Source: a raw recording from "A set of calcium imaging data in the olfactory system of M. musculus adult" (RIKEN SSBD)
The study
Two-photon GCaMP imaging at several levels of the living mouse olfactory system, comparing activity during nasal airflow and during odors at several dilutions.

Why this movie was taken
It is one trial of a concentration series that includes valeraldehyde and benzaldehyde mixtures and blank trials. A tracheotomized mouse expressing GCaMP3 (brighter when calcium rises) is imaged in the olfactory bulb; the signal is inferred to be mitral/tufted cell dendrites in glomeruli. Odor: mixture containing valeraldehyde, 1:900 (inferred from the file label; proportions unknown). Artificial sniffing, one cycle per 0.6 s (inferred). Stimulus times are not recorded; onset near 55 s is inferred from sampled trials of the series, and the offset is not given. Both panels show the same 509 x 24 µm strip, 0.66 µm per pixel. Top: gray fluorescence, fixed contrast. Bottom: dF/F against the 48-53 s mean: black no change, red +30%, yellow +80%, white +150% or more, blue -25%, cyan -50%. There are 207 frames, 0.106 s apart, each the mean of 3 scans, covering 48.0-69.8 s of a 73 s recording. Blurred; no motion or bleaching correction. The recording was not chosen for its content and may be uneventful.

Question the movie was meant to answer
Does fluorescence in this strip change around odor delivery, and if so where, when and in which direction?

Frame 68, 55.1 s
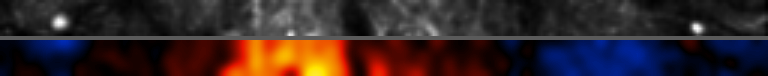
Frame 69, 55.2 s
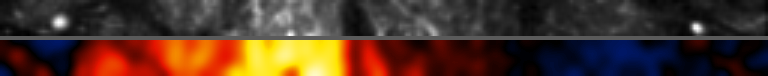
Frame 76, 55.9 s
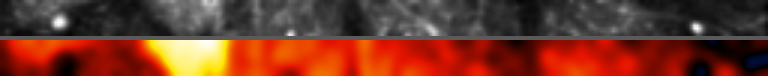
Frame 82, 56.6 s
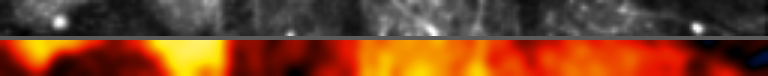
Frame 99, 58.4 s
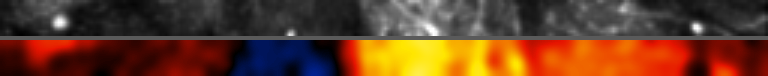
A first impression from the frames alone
One glomerulus responds, falls silent, then fires a second full-strength wave near the inferred odor offset. Seen: calcium jumps at 55.1 s to about 95% above baseline, then falls below baseline from about 57.3 to 61.8 s with almost no sniff ripple. Bursts then restart and reach 95-108% at 63.2-64.5 s. Per the notes, this tuft bursts on every sniff at 1:2700 and does not respond in the blank, so the middle silence probably depends on concentration. Inference: (a) sensory axons enter depolarization block or adapt, and recover as odor falls; (b) inhibition grows with concentration; (c) one mixture component antagonizes the receptor for the other and clears sooner at offset. The background offers no explanation, and (c) is not considered in the notes.

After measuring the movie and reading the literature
Strong odor silences a glomerulus; firing later returns
In one trial in one mouse, one of five scent-processing units in view responded when an odor apparently arrived, went silent for about four seconds, and responded strongly again for about four seconds as the odor apparently ended; the cause was not tested.

What could not be tested comes first: valve times, odor concentration, axonal input, single components and a repeat at this dilution are all unavailable. What follows is one glomerulus of five, in one trial of one mouse.

A glomerulus gathers the axons of sensory neurons carrying one receptor and passes their signal to mitral and tufted cells. At 1:900, glomerulus C brightens by 91% at the inferred odor arrival, sinks to 10% below baseline, stays flat from about 57.8 to 61.6 s, then fires seven sniff-locked bursts that peak at 106% at 63.87 s and fade by 66 s. During the silence even the clean-air sniff ripple is undetectable (0.004 against 0.073). Both waves fill the same pixels (correlation 0.94), all four sub-regions agree, no pixels clip, and neighboring glomeruli continue, so movement, averaging or display cannot explain it.

Early silence after an onset burst occurs in 3 of 5 movies: this one and both stronger benzaldehyde-labelled trials. At 1:2700 C bursts on every sniff until about 61.3 s; in the blank it does not respond. In the benzaldehyde-labelled trials ripple returns near 68-69 s at 1:300 and not before the end at 1:100. The second wave occurs in 1 of 5 movies. Whether the labels denote one mixture is unknown, so a dose series is suggested, not proven.

The best explanation, inferred at about even odds, is failure of sensory input at high drive, by spike block or fast adaptation, with recovery as drive wanes. Published glutamate imaging shows such concentration-dependent adaptation, and depolarization silences OMP-null sensory neurons. Three results count against a simple version. Glomerulus B goes silent at 1:900 and never rebounds. C and B also lose their ripple after odor-off at 1:2700, so ripple loss is not specific to strong odor. And the rebound is not a plain replay of the weaker response: its bursts lead C's baseline clock by 244-317 ms in 7 of 7 cycles against 51-163 ms in 9 of 9, although the 1:900 onset wave already leads by 199-230 ms in two.

Release from the imaged neighbor D is unlikely: C restarts while D is still about doubled, yet stays silent at a lower D level in the 1:300 benzaldehyde-labelled trial. Other inhibition, the reader's mixture antagonism, and an unrecorded valve event remain open.

Strong adaptation, non-monotonic glomeruli and offset responses are each in print. Nearest opened is PMC8059884; the offset wave and the lost airflow ripple are what remain. The source paper and two older papers could not be read, and the file label implies the series was plotted.

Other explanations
1. Bulbar inhibition that rises with concentration and is later released: about 25%. For: C resumes near odor-off; lasting post-odor suppression of C and B at 1:2700 fits inhibition or an after-effect; modelled in PMC11908152. Against the imaged neighbor D as its source: C starts rising at 61.9-62.0 s while D is still +1.0 to +1.2, yet with benz 1:300 C stays at -0.27 or lower when D is only +0.35 (65-66 s), and C is silent at 1:2700 while D falls. Unimaged or intraglomerular inhibition is not excluded.
2. Mixture antagonism, the blocking component clearing sooner: about 8%. For: it predicts a rebound after odor-off; odor antagonism in sensory neurons is reported (PMC7335155, abstract). Against: needs delay to permit the onset burst; must also remove the airflow ripple. Untested without single components.
3. Second odor pulse, valve or flow event near 62 s: about 10%. Against: D, E and B do not rise then; C shows nothing then in the 4 other movies; the wave builds over 4 sniffs. For: no valve record, and D responds in the blank at 55.8 s, so such events occur in this rig.
4. Motion, focus, clipping, averaging: about 1%.
5. Postsynaptic rebound firing after inhibition: about 6%; not separable from 1 here.

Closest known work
Nearest, opened: PMC8059884 (passages). Same: glutamate input onto mouse M/T dendrites changes from sniff-locked at low concentration to strongly adapting at high, most in a sensitive glomerulus; M/T suppression mirrors input suppression. Left as new: the offset second wave, and loss of the airflow ripple, neither seen in the passages read.
PMC7198493 (passages): depolarization-induced silencing; OMP knockout cells, no bulb; heterozygous neurons kept firing under sustained puffs.
PMC6045664 (passages): proposes depolarization-induced Na-channel inactivation via Ano2 at high odor; no silence-then-rebound in the passages read.
PMC11908152 (passages): non-monotonic M/T glomeruli, benzaldehyde among the odors; authors say theirs is not rapid adaptation.
PMC6768483 (passages): odor-removal responses in lateral-bulb sensory glomeruli, mostly at low concentration, unlike here.
PMC3578271 (passages): offset responses in juxtaglomerular neurons. PMC6397952 (passages): M/T cells sensitive to concentration decrements. Neither shows this glomerular sequence in the passages read.
PMC4585128 (passages): peripheral habituation; cites Lecoq 2009 for fast peripheral adaptation at high odor.
Not openable: Lecoq 2009 (PMC6666444), Reisert & Matthews 1999 (PMC2269541).
PMC7335155 (one methods passage; abstract): odor antagonism.
Recalled, not found: depolarization block in Drosophila larval sensory neurons.

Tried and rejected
Motion, duplicated frames, clipping and saturation. Disinhibition by neighbor D, tested at matched D levels and by onset order. Washout replay of the 1:2700 response: phase and duration differ, but phase overlaps less clearly with the 1:900 onset wave. Sniff clock drift: C's phase in the blank stays within 8 deg of baseline; E returns to -1±6 deg late in the 1:900 trial. Dropped from the first draft: reading ripple loss as specific evidence for block, since it also follows odor-off at 1:2700. A further movie could not be opened. The 'gap' ROI brightens with its neighbors and was not used as a control.

